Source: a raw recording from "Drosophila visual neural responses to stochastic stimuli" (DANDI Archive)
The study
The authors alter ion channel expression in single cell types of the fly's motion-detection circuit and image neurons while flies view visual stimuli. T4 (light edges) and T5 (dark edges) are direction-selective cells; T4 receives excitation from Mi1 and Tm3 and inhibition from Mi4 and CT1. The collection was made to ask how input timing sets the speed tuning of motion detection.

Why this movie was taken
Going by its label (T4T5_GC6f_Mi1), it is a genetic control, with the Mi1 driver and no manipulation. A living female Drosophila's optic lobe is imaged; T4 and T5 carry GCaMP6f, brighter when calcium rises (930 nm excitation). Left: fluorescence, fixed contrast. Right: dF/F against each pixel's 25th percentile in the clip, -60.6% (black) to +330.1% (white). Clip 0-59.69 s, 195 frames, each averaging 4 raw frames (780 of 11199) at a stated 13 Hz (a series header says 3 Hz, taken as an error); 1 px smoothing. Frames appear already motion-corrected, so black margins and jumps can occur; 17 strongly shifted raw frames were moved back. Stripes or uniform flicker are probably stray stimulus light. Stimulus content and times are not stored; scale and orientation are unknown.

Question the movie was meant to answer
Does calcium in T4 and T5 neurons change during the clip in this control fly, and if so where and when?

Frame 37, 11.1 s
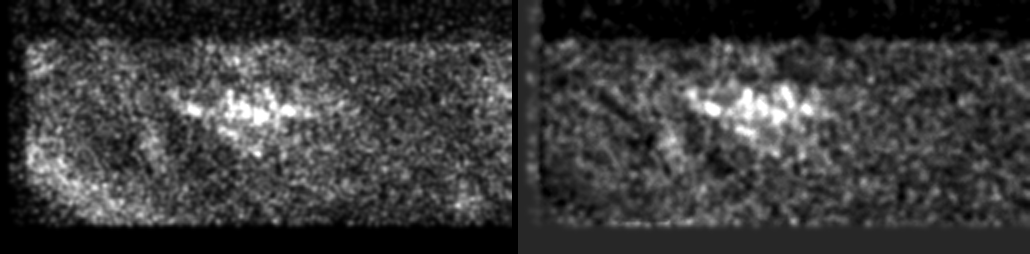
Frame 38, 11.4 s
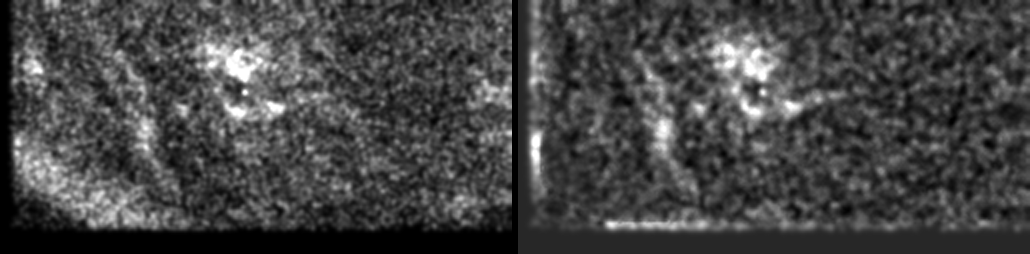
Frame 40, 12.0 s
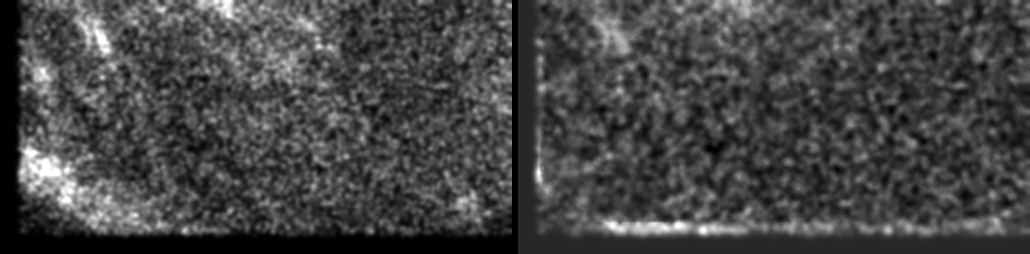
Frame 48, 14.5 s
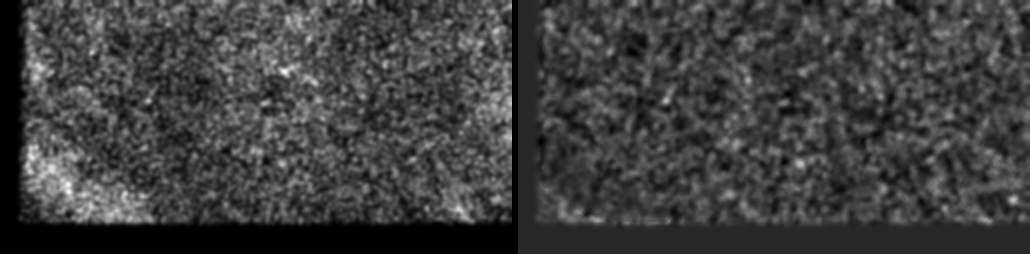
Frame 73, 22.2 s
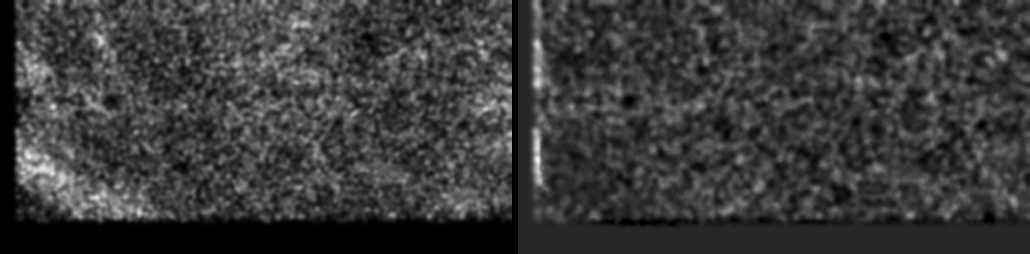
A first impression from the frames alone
Bouts under falling light leave long calcium tails; bouts under rising light vanish within a fraction of a second. Seen: in the first bout (rising light) the intense row at 11.1 s is largely gone by 11.4 s and the deep sites by 12.0 s. The third bout's cluster at 33.8 s is near noise by 34.8-35.1 s. In the second bout (falling light) a row stays raised until about 25 s, and in the fourth puncta persist near the original sites until about 51 s, roughly 4 s after the peak. All signals use the same GCaMP6f, so indicator decay alone cannot explain both. Inference: dark-edge arbors (probably T5) may have slower calcium entry or clearance, or may keep being driven while the screen darkens. Light-edge arbors (probably T4) may instead be actively cut off, for example by trailing inhibition. Neither background nor indicator predicts this asymmetry. Caveats: two bouts per polarity in the clip, polarity inferred, and slight movement in depth could shorten the light bouts.

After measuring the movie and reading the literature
Motion neurons glow on after dark steps
In all six fruit flies examined, calcium in motion-detecting neurons fell quickly after every kind of response, but a faint remainder was more often left (172 of 284 sites, against 131 of 365) when the stray light suggested the screen was darkening rather than brightening; why is not known.

What could not be tested comes first. Stimulus times, edge direction, separate T4 and T5 labels and a depth marker are missing, so the cause and the cell types remain inferred.

The main movie has four bouts, alternating between rising and falling stray light. Active pixels stay above the quiet range until about 12.3 and 34.5 s in rising-light bouts, and until 25.2 and 50.8 s in falling-light bouts. Part of the rapid loss in the first bout is activity moving across the arbors.

At single sites, half of the signal is lost within about 0.2 s in every bout, near the frame limit; polarity makes no significant difference. What differs is a weak remainder 0.9-2.2 s after peak: medians of about 0% of peak under rising light and 8% under falling light, or -1% and 9% after subtracting matched quiet pixels. It is detectable at 18 of 43 falling-light sites and 5 of 27 rising-light sites, so most dark sites in this movie do not show it.

Over six flies the counts are 172 of 284 and 131 of 365 sites. The median is larger for falling light in 6 of 6 flies (p=0.031), with a two-sided baseline and without registration too. One fly is marginal, one has overlapping bout durations, and static features in three flies drift the same way, once by more than the sites do. The 12 main-movie sites responding to both polarities show almost no tail. The size is therefore uncertain.

Continued stimulus drive remains the best single explanation, at about 45%. In the main movie tails end with or before the light fall, activity re-rises in the last bout, and tail and light-fall durations correlate over 12 dark bouts (rho=0.64). Against it, tails outlast the light fall in 7 of 12 dark bouts, all in other flies; re-rises occur at 31 of 284 dark sites; and tail size does not depend on when a site peaks. A sustained dark response of T5, about 30%, is thus a strong rival. Tm9 is described as low-pass with sustained OFF flash responses, while whole-cell work finds T5 bar dynamics similar to T4. Slower clearance and active T4 cut-off have little support.

Frame averaging hides fast differences but should not create the tail; display clipping could inflate it and was not tested. With two bouts per polarity in each clip, order and direction are confounded with polarity. The source paper could not be opened. This is a modest, repeatable tendency. The full recordings and stimulus log would decide it.

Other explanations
(1) Sustained synaptic response of T5 to darkness after the edge passes (for example through low-pass Tm9): about 30%. For: tails outlast the light fall in 7 of 12 dark bouts; Tm9 is described as low-pass and sustained to OFF flashes. Against: T4 also has low-pass partners; 112 of 284 dark sites lack a detectable pedestal. Not testable without stimulus times.

(2) Optics, depth motion or baseline: about 12%. For: static-feature controls in rec_15982536, rec_15983425 and rec_15982347 shift up in dark bouts by up to 0.20 and down in light bouts of the latter two by up to 0.22 of site amplitude; in one bout (rec_15982536 OFF2) the control, 0.195, exceeds the site tail, 0.159. Quiet pixels have a positive brightness slope in most dark bouts. Against: main controls are -0.06 to 0; the sign survives brightness-matched subtraction and a two-sided baseline in 6 of 6 flies. Of 142 sites responding to both polarities 67% have the larger dark tail, but in the main movie the 12 such sites show -5% and 0.2%. Depth change is untested: no red marker.

(3) Intrinsically slower calcium entry or clearance in T5: about 10%. For: half-fall is nominally slower in 4 of 6 flies. Against: that difference is not significant (fly p=0.31), durations vary within a fly.

(4) Active cut-off of T4 by trailing inhibition: about 3%. No undershoot; manipulated flies are single animals.

Different edge direction or speed for light and dark is not separable and could sit inside the main explanation.

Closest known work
Nearest: PMC8371135 (opened, passages): sustained Tm9 responses to OFF flashes and Tm9-T5 coupling. Same: a sustained OFF signal reaching T5. Different: not T5 edge-evoked tails compared with T4. What is left as new is only the T4/T5-population calcium pedestal, larger under falling light in 6 of 6 flies.

PMC7069908 (opened, passages): review, Tm9 low-pass, Tm1/2/4 band-pass, T4 with low-pass Mi4 and Mi9.
PMC6917495 (opened, passages): whole-cell T5; bar-response dynamics similar to T4, hyperpolarisation after the peak; speaks against a generally slow T5.
PMC13211874 (opened, passages): ON/OFF edges used to select T4/T5 terminals; T4 flash-response decay under C2/C3 block; no OFF-against-ON tail comparison in the passages read.
PMC5582866, PMC5737883 and PMC10673857, opened in passages: T4/T5 responses, no such comparison seen.
PMC6338461: not opened.

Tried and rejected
Uniform stray light: removed by local surround subtraction. My registration as cause: unregistered traces give 6 of 6. Pre-bout baseline as cause: pre-plus-post baseline gives 6 of 6. Weaker signals looking shorter: main amplitudes match (Z 7.1, 7.3). Rejected from my first version: that the fast phase is shown to be equal (only no significant difference), and that tails generally track the falling light (true of the main fly, not of most other bouts). Averaging and excerpting: averaging 4 raw frames (0.31 s) hides any difference in the fast fall and cannot by itself make a multi-second polarity-dependent tail. The per-pixel baseline of the dF/F panel was not used; fluorescence was. Reconstructing from 8-bit display may clip bright peaks and so inflate relative tails; saturation was not tested. The 60 s excerpt holds just two full bouts per polarity, so order, direction and slow drift are confounded. Scripts at checks failed and were rerun. The record was read early but holds no result on this.

